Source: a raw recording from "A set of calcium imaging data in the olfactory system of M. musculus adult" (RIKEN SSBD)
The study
In vivo two-photon GCaMP imaging of the adult mouse olfactory system, from sensory neurons to mitral/tufted (M/T) cells, comparing activity during nasal airflow (natural breathing, artificial sniffing or continuous flow) and during odors at several dilutions.

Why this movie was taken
It is one of a series of short scans of the dorsal olfactory bulb, recording ongoing activity with no odor listed. The mouse is anesthetized; GCaMP3 (brighter when calcium rises) reports M/T cell dendrites in glomeruli. Both panels show the same 509 x 509 µm field, 1.99 µm per pixel. Left: fluorescence in gray, fixed contrast, gamma 0.8, lightly smoothed. Right: dF/F against the mean of the whole movie (5 µm blur, detector offset not subtracted): black no change, red +12%, yellow +32%, white +60% or more, blue -10%, cyan -20%. There are only 3 frames, 0.429 s apart (0.0 to 0.9 s), and the baseline is the mean of this short movie, so colors are relative to it. No motion or bleaching correction. Sniff times and airflow condition are unknown; the scan is too slow to resolve sniffs, and fast flicker or banding may be aliasing.

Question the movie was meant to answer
Without a listed odor, does M/T dendrite fluorescence change over this short scan, and if so, where in the field?

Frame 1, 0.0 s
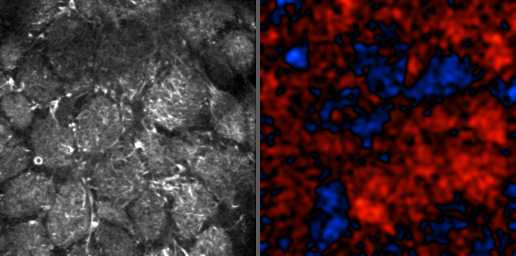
The dorsal olfactory bulb is showing uneven M/T calcium, with neighbouring glomeruli at different levels relative to their own means. Each rounded, fibrous territory is a glomerulus, where axons of sensory neurons expressing one odorant receptor release glutamate onto the apical dendritic tufts of mitral and tufted cells. GCaMP3 fills those tufts, so the glomeruli stand out as textured balls; the darker gaps probably hold unlabelled juxtaglomerular cells and vessels. When the tufts depolarize, calcium enters and GCaMP3 brightens, while local inhibitory interneurons shape the response. In other work, air movement in the nose is thought to drive sensory neurons without odor, partly by mechanosensation (PMC7378796). The scan asks whether such ongoing activity appears here.

At this moment about three quarters of the field sits above its short-movie mean, most strongly (about 8 to 9%) in a small, dim, wedge-shaped territory touching the oval glomerulus and in several glomeruli on the far side of the large, bright-tufted one. The oval glomerulus is the exception beside that wedge, about 3% below its mean. The large glomerulus is split, low at one end and high at the other, and a dim corner between glomeruli far from it is lowest of all, near -10%. The sharp border between oval and wedge favours dendritic calcium over random noise. Because the mean includes this frame, "low" does not mean inhibited, and the widespread high start could include brightness loss during scanning as well as calcium.

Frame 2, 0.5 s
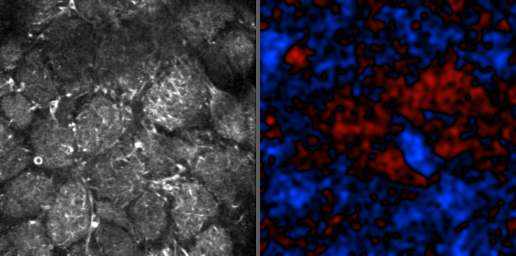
M/T dendrites across much of the field lose fluorescence while a few glomeruli gain it, so the ongoing signal is not one uniform rise or fall. Whole-field fluorescence falls by about 4%, and the area above its mean shrinks from three quarters to about a third. Against that trend, the low end of the large, bright-tufted glomerulus climbs from about 5% below its mean to about 5% above, while its other end, high before, falls back towards its mean; the rounded glomerulus nearer the centre also rises slightly. A compact, sharp-edged territory beside the large one drops from about 5% above to roughly 10% below its mean, while tissue flanking it stays raised. The wedge beside the oval glomerulus loses its high signal, several glomeruli at the field's edges dip, and the dim corner that was lowest jumps to about 6% above. The oval glomerulus is now close to its mean.

The compact drop suggests one glomerulus's tufts losing calcium, probably because sensory input waned or local interneurons inhibited them; GCaMP3 decay times of about 0.22 to 0.25 s, measured in heart cells (PMC4630588), would allow this within 0.43 s. Sniff phase or receptor-specific airflow sensitivity could explain the differing directions. The general dimming could include bleaching or drift, and the broader patches that cross glomerular borders could include slow-scan aliasing or a slight change of focal depth.

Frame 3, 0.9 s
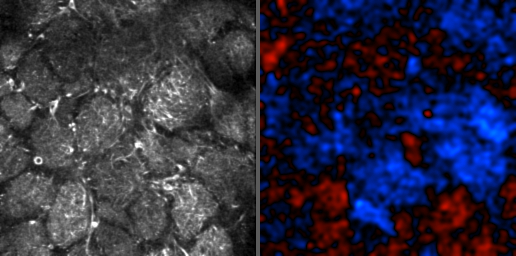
M/T dendrites keep changing in opposite directions, and several glomeruli reverse within one frame interval. The compact territory beside the large glomerulus climbs from its dip to slightly above its mean, while the tissue flanking it and the glomeruli on the far side of the large one fall to about 10% below theirs. The large bright-tufted glomerulus falls less, to about 4% below on average and about 7% at the end that started high. The oval glomerulus rises to about 3% above its mean, along with several others across the same part of the bulb, including a second bright-tufted one. The small wedge touching the oval goes on falling to about 10% below, having been among the highest territories 0.9 s ago. A glomerulus at the edge of the field, near the dim corner, also swings from about 10% below to 6% above.

Broad bands of shared change could reflect rows scanned at different sniff phases, or a change of focal depth. Neither easily explains neighbours such as oval and wedge, which share rows yet move oppositely across a sharp border. That pattern probably reflects glomerulus-specific drive at different phases, perhaps from airflow and shaped by local inhibition. So dendritic fluorescence does change without a listed odor, mostly by a few percent and by about 10% in the strongest territories. Three frames cannot establish a rhythm or its cause.

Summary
Each glomerulus gathers axons of sensory neurons expressing one odorant receptor, which excite the apical tufts of its mitral and tufted cells; calcium entry then brightens GCaMP3. Here the glomerular layout stayed stable, with no measurable sideways movement, while tuft fluorescence shifted modestly and unevenly. At 0.0 s, about three quarters of the field was above its mean, most strongly a small wedge-shaped territory touching the oval glomerulus; the oval one and one end of the large, bright-tufted one were low. By 0.5 s the field had dimmed by about 4%, yet the low end of the large glomerulus had risen as its other end fell back, the oval one was near its mean, and a compact territory beside the large one had dropped from about 5% above to 10% below. At 0.9 s, that territory had recovered while its flanking tissue fell, and the oval glomerulus was above its mean while the wedge was about 10% below. Sensory and M/T activity follows breathing without odor in other work, with the sensory drive thought to be partly mechanosensory (PMC7378796), so airflow-driven input, shaped by local inhibition, could produce such differences. Sniff timing is unknown, so this link remains a guess, and broad patches crossing glomerular borders may include focal-depth or scan-timing effects.

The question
Partly. M/T dendrite fluorescence does change without a listed odor, mostly by a few percent and by about 10% from the mean in the strongest territories. The best-localized changes are in the wedge beside the oval glomerulus (about +9% falling to -10%), the oval one itself (a smaller opposite change, about -3% to +3%), and the compact territory beside the large glomerulus (+5%, -9%, +1%). Their glomerulus-like outlines and opposite signs favour local activity. They do not exclude a general drift underneath: the whole field lost about 5%, and another short scan of the series also dimmed by about 4%, so bleaching or another onset effect may add to the early highs and late lows. The movie cannot show whether airflow drives the local changes or whether they are rhythmic. A faster no-odor scan of the same series shows a clear rhythm near 2.9 Hz, strong in some territories and weak in others, with different timing. If such a rhythm ran here, one image every 0.43 s would be too slow to follow it. Each frame contributes a third of its own baseline, so every rise requires a fall elsewhere in time, and a low value does not demonstrate inhibition.

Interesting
1. The oval glomerulus and the wedge touching it changed in opposite directions between 0.0 and 0.9 s, by more than the noise expected for areas of their size. The opposite change is well supported, but its cause is not: different sniff phases, lateral inhibition or aliasing of a faster rhythm are all possible (low confidence in any one). Fast line scans with recorded breathing, then blocking local inhibition, would test it.

2. At 0.0 s the large glomerulus graded from about 5% below its mean at one end to about 8% above at the other. Its tufts may belong to mitral or tufted cells with different timing. Alternatively, if rows are scanned in turn, its two ends were read about 0.13 s apart, enough to catch different moments of a breathing-locked rise; tilt through focus is a third possibility. Confidence is low. Fast scanning plus a calcium-independent red marker would separate these.

3. A bright ring with a dark centre, about 12 µm between the crests of its wall, lies among the glomeruli in every frame. It is probably a superficial tufted cell body with GCaMP3 excluded from its nucleus (moderate confidence), as a nearby triangular cell with a dark centre and a tapering process also suggests, though a vessel cross-section could look similar. It dims only a few percent, much like the tissue around it. A z-stack with vascular dye would identify it, and longer recording could compare its activity with nearby tufts.

